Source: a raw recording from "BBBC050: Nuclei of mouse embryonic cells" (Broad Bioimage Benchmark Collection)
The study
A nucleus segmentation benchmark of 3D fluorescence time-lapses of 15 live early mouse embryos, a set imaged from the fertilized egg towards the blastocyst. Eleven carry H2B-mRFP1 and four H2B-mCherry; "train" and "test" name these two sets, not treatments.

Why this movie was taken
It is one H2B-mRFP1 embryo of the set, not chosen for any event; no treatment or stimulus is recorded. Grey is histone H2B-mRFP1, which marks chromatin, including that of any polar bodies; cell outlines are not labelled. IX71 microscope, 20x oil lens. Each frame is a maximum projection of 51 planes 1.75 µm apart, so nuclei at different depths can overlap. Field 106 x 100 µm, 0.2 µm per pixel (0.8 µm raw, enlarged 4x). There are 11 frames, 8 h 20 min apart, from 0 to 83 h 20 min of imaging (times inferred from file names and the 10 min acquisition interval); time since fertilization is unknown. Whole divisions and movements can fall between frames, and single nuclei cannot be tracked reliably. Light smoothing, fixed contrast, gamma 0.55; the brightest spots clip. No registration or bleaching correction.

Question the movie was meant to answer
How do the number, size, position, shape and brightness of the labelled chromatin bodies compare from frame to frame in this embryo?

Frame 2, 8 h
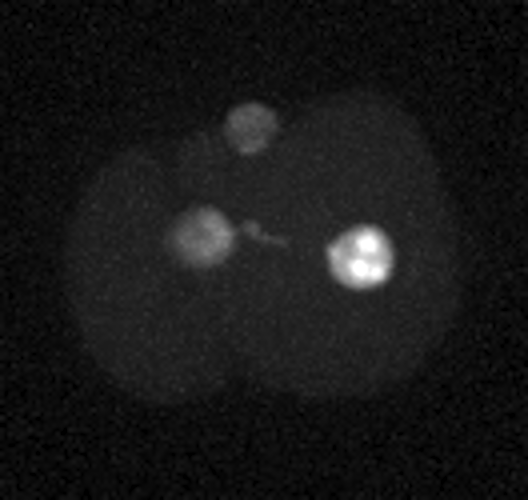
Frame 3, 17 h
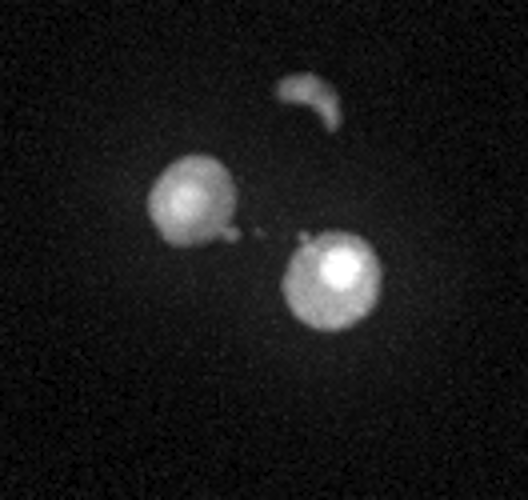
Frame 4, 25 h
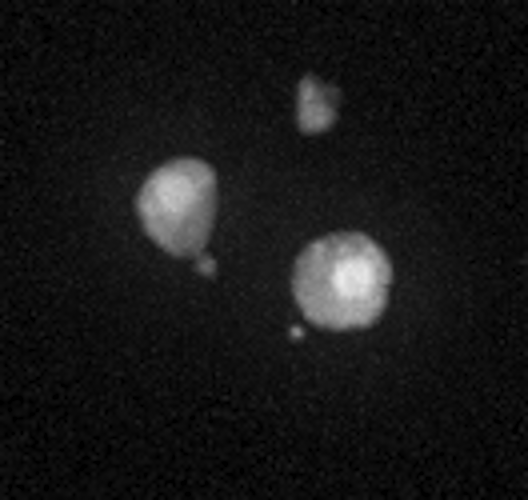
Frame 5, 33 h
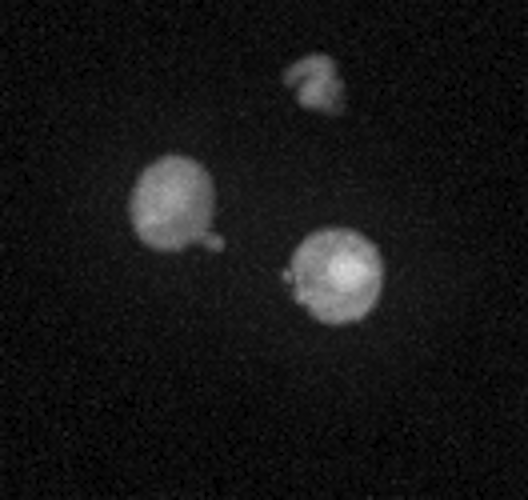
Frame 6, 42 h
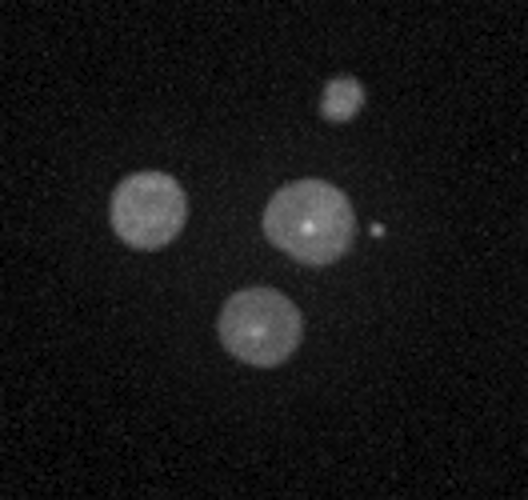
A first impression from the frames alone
Remnants of the suspected first-cleavage bridge shift together and may still be mechanically coupled 17-25 h after it was seen. Seen: at 17 h both nuclei carry small buds roughly facing each other, with a speck between them. At 25 h both remnants are displaced to the same side of the internuclear axis, the gap between them looks widest, and one nucleus is teardrop-shaped toward its body. At 33 h both remnants have swung back toward the axis, the gap is shorter and the nucleus is rounder. The axis between the nuclei hardly changes. Inference: the notes treat the remnants as severed and moved by separate nuclear rotation. Movement in the same direction, with greatest deformation at greatest separation, could instead mean a thin chromatin or envelope tether, or shared anchoring to the cell-cell contact or midbody, lasting most of the two-cell stage. Only three time points exist and the identity of the body on the rounder nucleus is uncertain.

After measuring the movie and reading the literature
No visible tether links two-cell chromatin remnants
In one abnormal mouse embryo, small chromatin remnants beside the two nuclei changed position over about 17 hours, but no labelled thread was seen joining them at the last two of three time points, and embryos without such remnants had nuclei stretched just as much, so a lasting tether is not supported.

The decisive tests cannot be run: 10 min 3D tracking, a membrane or midbody marker, and cutting. What follows is one embryo, three projected frames. Motion in depth could create or hide gaps, swings and buds, and the 8 h 20 min excerpting could hide replacement of one body by another.

The first cleavage leaves a beaded chromatin string at 8 h. At 17 h there are a bud on each nucleus and a speck between. The reader's positions are right: the gap runs 14.2, 22.0, 15.2 um, and left-nucleus aspect ratio 1.11, 1.26, 1.18. "Shift together" is too strong, since about their own nuclei the bodies turn oppositely, by 25 and 104 degrees at first, and the right one does not return.

Evidence against a lasting link: no thread appears at 25 or 33 h (2 of 2 frames), by a measure that finds the 8 h string at z 23 and injected threads about a quarter as bright on all six paths tried. The teardrop's long axis lies 63 degrees from the line to the other body, whereas human nuclei with intact bridges stretch along them. In the three other embryos, 12 of 12 nucleus measurements at the matching frames are elongated across the internuclear axis, and all three embryos reach aspect ratio 1.26 or more, with no bodies. The free right speck at 25 h is brighter than the buds at 17 and 33 h, even when pasted beside the nucleus as a control, so it may not be one body.

Evidence against my reading: the 25 h nucleus has the strongest taper of 26 measurements (0.078; controls up to 0.057), and its tip points at its own body. At 17 h faint material lies between speck and right bud, above 61 control placements, so part of the strand may persist then. A local attachment of the left bud to its own nucleus remains plausible.

Chance is adequate for the rest: independent bodies reproduce the same-side swing in 22% of simulations, and the widest middle gap as well in 9%. Embryo roll is unlikely, as the polar body barely shifts. An unlabelled link is not excluded, though mouse first cytokinesis normally closes about 15 h after cleavage and these frames are at least 16.7 and 25 h after it; this embryo is slow.

The source paper reports embryo 10, presumably this one, as abnormal and short of 16 cells. Nearest known work is live HeLa imaging of buds and micronuclei from bridges, with segregation-error micronuclei shown in mouse embryos. Seen: fragments that change position. Untested: cause.

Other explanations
1. Histone-bearing tether intact at 25-33 h (about 3%). For: a strand at frame 2 and partly at frame 3; taper toward the body. Against: none found at frames 4-5; long axis far from the line between bodies; right nucleus AR 1.06 although its body moves most; AR still 1.18 when the gap is back to 15.2 um. A thread under a quarter of the frame 2 brightness, or a strongly curved one, is not excluded.
2. Unlabelled envelope thread, midbody or shared contact anchor (about 8%). For: taper; the first mouse cytokinesis stays open about 15 h (PMC8843819). Against: frame 4 is at least 16.7 h and frame 5 at least 25 h after cleavage; a simple shared anchor does not predict a 7.8 um wider gap. Not testable with H2B.
3. Whole-embryo roll about the internuclear axis (about 5%). Against: polar body offset -29.9, -29.5, -33.6 um while the right body would need roughly 90 deg; its along-axis position also changes, -9.6 to -4.2 um. The polar body could slip.
4. Purely imaging artefact (about 2%): bodies are far above noise.
Remainder about 2%, other causes.
A switch of identity of the right body between frames is compatible with the best explanation, about even odds, and would remove the co-motion.

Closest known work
NEAREST: PMC2851613 (opened, passages), live HeLa H2B-GFP: micronuclei and nuclear buds form from anaphase chromatin bridges, and micronuclei last up to a cell cycle. Same process; cell type and stress differ. Nothing established is left as new here; only an untested co-motion in one embryo.
PMC6972754 (opened): live H2B-mCherry mouse embryos; early segregation errors form micronuclei and lower blastocyst rate. No tether tracking in the passages read.
PMC8998204 (opened): damaged zygotes give two-cell embryos with chromatin fragments outside the nuclei.
PMC7347108 (opened): human-cell bridges, median lifetime about 10 h, broken by actomyosin force; long-lived bridges exist.
PMC12528419 (opened): human nuclei elongate parallel to intact bridges; the direction is not met here.
PMC8843819 (opened): mouse first cytokinesis closes about 15 h after two-cell formation; no chromatin bridge.
PMC10875028 (opened): review of embryo micronuclei. Vazquez-Diez et al. 2016, cited there, not opened.

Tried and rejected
Corrected from my first draft: long-axis angles in a check were mirrored (now); thread sensitivity of "a tenth" held only for straight paths; the claim that frame 3 signal was essentially the speck is withdrawn.
The compact-body detector missed the right buds touching the nucleus at frames 3 and 5, so its absence in controls was not sufficient; the radial edge test finds those buds, and was used instead. It would miss bodies above or below a nucleus.
Local-ring photometry was replaced by ring-matched photometry with pasted bodies, which still reads low; the mismatch is suggestive only.
A second bump at frame 5 (302,297) is not an edge protrusion.
Embryo bridge searches showed no persistent interphase bridge between blastomeres by title or opening: weak evidence. A check failed on syntax.

